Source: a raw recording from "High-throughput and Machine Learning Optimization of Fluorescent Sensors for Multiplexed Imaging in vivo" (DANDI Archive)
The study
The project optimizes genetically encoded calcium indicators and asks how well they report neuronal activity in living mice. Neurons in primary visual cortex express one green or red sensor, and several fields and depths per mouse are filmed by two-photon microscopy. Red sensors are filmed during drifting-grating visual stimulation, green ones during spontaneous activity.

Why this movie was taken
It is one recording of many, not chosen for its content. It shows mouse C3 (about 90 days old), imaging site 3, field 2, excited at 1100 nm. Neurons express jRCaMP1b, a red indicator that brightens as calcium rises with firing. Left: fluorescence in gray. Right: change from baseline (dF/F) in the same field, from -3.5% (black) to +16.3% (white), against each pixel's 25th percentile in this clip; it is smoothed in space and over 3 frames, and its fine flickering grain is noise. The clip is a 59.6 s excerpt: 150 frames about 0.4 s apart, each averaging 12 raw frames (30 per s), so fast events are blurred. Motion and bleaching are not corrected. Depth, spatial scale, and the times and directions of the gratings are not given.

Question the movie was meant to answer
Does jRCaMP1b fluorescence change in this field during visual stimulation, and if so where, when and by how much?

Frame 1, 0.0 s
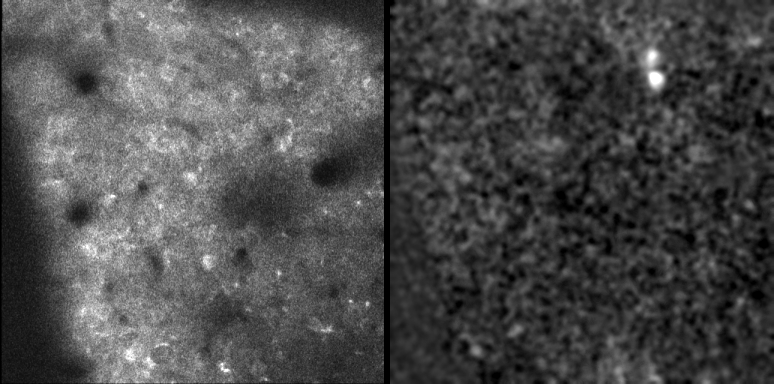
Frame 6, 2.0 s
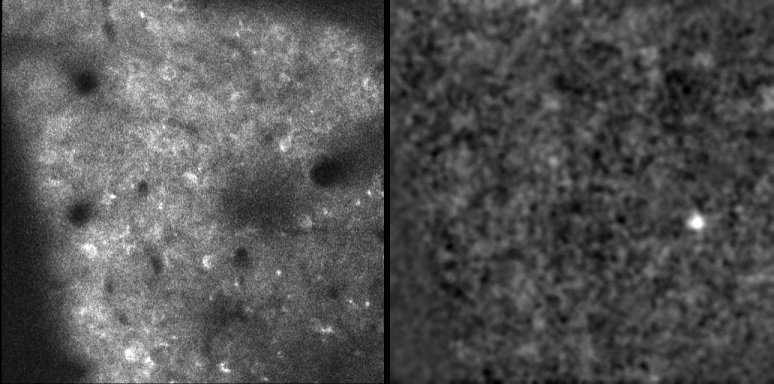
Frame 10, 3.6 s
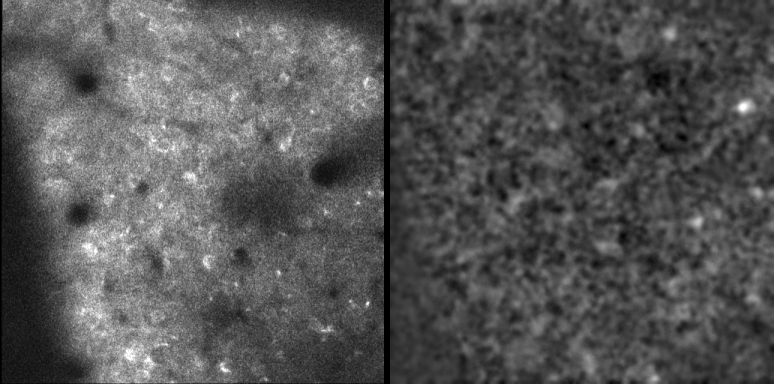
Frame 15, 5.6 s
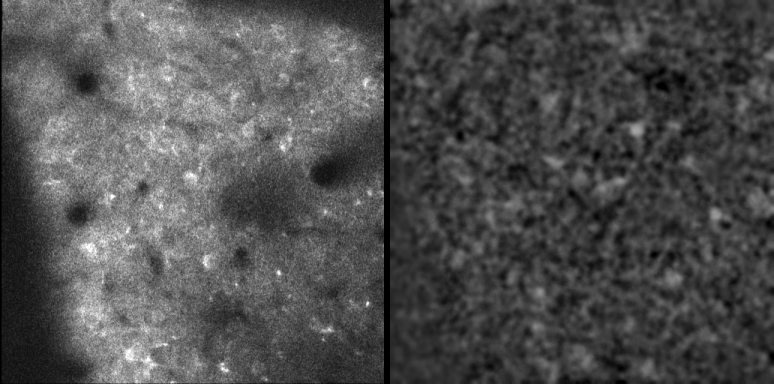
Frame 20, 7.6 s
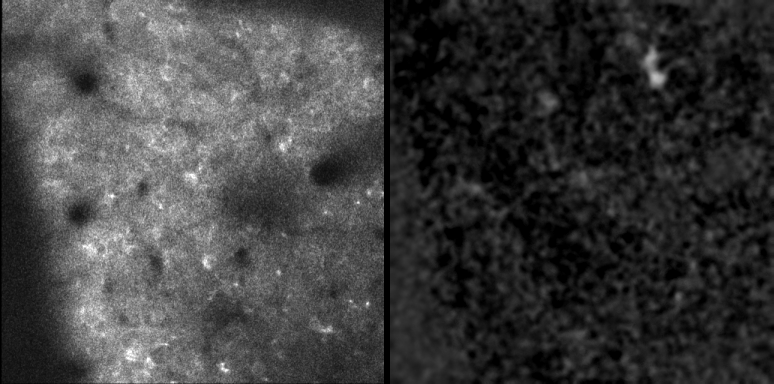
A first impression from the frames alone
Compact sites tend to recur after 32 s, so the order of cell activation appears to repeat every four 8 s cycles. Seen: the site below the shadow holds a plateau at 26-30 s and is bright again at 59.6 s; a small site at the lower far edge is bright at 28.8 and 59.6 s. Earlier measurement in the notes: mean site correlation at a 32 s lag is 0.45, against about 0.16 when cycles are shuffled. Inference: an eight-direction set in fixed order would bring back the same orientation, moving the opposite way, after four trials. Orientation-selective cells would then recur at 32 s and direction-selective ones at 64 s. This could recover stimulus identity from a recording with no log.

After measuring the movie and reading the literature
Cells tend to reactivate every fourth grating
In mouse visual cortex watching gratings, the overall pattern of spots that brighten on one 8-second trial tends to return four trials (32 s) later in all six films, though fewer than half of the individual spots follow it best, as orientation-tuned cells would do if the gratings came in a repeating order.

Neurons in mouse primary visual cortex are usually tuned to the orientation of a grating, and many respond to it whichever way it drifts. If eight directions come in one fixed order, each orientation returns four trials later, moving the opposite way. The first reader proposed that this shows in an unlogged recording. The decisive tests (the log, the 64 s lag, the full recording, a spontaneous movie) cannot be run here, so the recurrence is seen and its cause is inferred.

The tissue in this field brightens every 8 s. With the local surround subtracted, the 40 most variable sites resemble themselves best after 32 s (mean r = 0.46, against 0.10-0.19 at the other multiples of 8 s). Nineteen of 40 are best at 32 s; over six movies 103 of 240, with 48 expected, so this is a tendency and not a rule. Whole-field response maps four trials apart are the two most alike of 15 pairs (p = 0.022). The effect survives removal of the most variable pixels and is absent late in the blank and in the darkest pixels. The site below the vessel shadow is an excellent example (r = 0.86); the lower far edge site is not (r = -0.06), and another bright site fires in three successive trials and barely later.

The map test is positive in six of six movies, covering two mice and two sensors (pooled p about 5e-6). Other tests are less uniform. Movie 577 fails the site test (best lag 8 s) and the partner test (p = 0.08). A cruder block test misses p = 0.05 in three of six, including this one. In the two jRGECO1a movies dark pixels show a similar, non-significant pattern, so the signal there is not cleanly confined to cells.

Averaging over 0.4 s and a fixed per-pixel baseline cannot create a 32 s period; excerpting only limits how many repeats are seen. Drift is 0.1 px or less, and sites prefer different trials, against one common slow rhythm.

The nearest paper opened, PMC4846379, used these sensors with 4 s blank, 4 s grating, eight directions and five repeats in 320 s, and reports orientation-tuned, stable responses. These recordings last 321 s, and in the four jRCaMP1b fields the response follows that blank-first timing. What is left as new is that the gratings in this dataset followed a repeating order. Whether that is eight directions or four orientations, and whether the steps are sequential, is untested or inconclusive. The biology is ordinary orientation tuning; the gain is practical.

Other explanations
1. Four orientations repeated ten times: predicts the same 32 s recurrence and no extra gain at 64 s. Untested, since no clip reaches 64 s. Against it, the published protocol of equal length uses eight directions. 12%.
2. Slow physiology or motion with a 32 s period: predicts a common phase across sites and recurrence in the blank. Against: in-plane drift 0.1 px or less (z motion not measurable), site-specific preferred trials, nothing in the late blank in 5 of 6. For it: 590 keeps a blank effect (0.085, p = 0.019), perhaps carried-over calcium, and its dark pixels are not clean. 4%.
3. Chance or a few bright sites: against, pooled p about 5e-6, and the effect remains without the top 10% of pixels in 6 of 6. Under 1%.
4. Random order within sets: predicts no excess at four trials; contradicted in 6 of 6 by the map test. 2%.
5. Projection, averaging or excerpting: 12-frame averaging and the 3-frame running mean span 0.4-1.2 s and cannot make a 32 s period; the percentile baseline is constant per pixel, and the tests used the left panel. Excerpting limits the test to 2-3 four-apart pairs per movie and hides 64 s, but the excerpts start at different raw frames. Stimulus-screen light leaking into the detector could add a pattern repeating with the gratings in dark pixels; it would not explain compact sites. Under 2%.

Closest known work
PMC4846379 (opened), the nearest: introduced jRCaMP1b and jRGECO1a; same sensors and area, 4 s blank + 4 s grating, eight directions at 45 degrees, 5 trials each, 320 s; reports transients stable across trials and tuned to orientation (text; captions of Figure 3 and its supplement 1). Same: the biology and probably the stimulus. Differs: the passages I read do not state presentation order, and directions were known there. Left as new: only that, in this unlogged dataset, responses recur every four trials, so the order was repeating.
PMC6181368 (opened): eight-direction gratings with jRGECO1a, three tuned neurons in Fig 3b per its caption; same kind of result, different mice.
PMC10441480 (opened): eGCaMP sensor engineering, not this result.
PMC7092962 (search hit, not opened): depth dependence of selectivity in mouse V1.

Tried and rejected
Whole 8 s block correlation: right direction in 5 of 6 movies but weak (p 0.02-0.53); replaced by blank-subtracted response maps on the same data, a choice made after seeing it, though the site autocorrelation had already been run on all movies. Partner-to-best ratio as direction selectivity: rejected as biased by choosing the best trial. Sequential-order test: inconclusive. A common preferred trial across fields: no consistent preference. Lower far edge example: rejected. Darkest-pixel control: clean in 582, 583 and 578, not clean in 590 and 591.

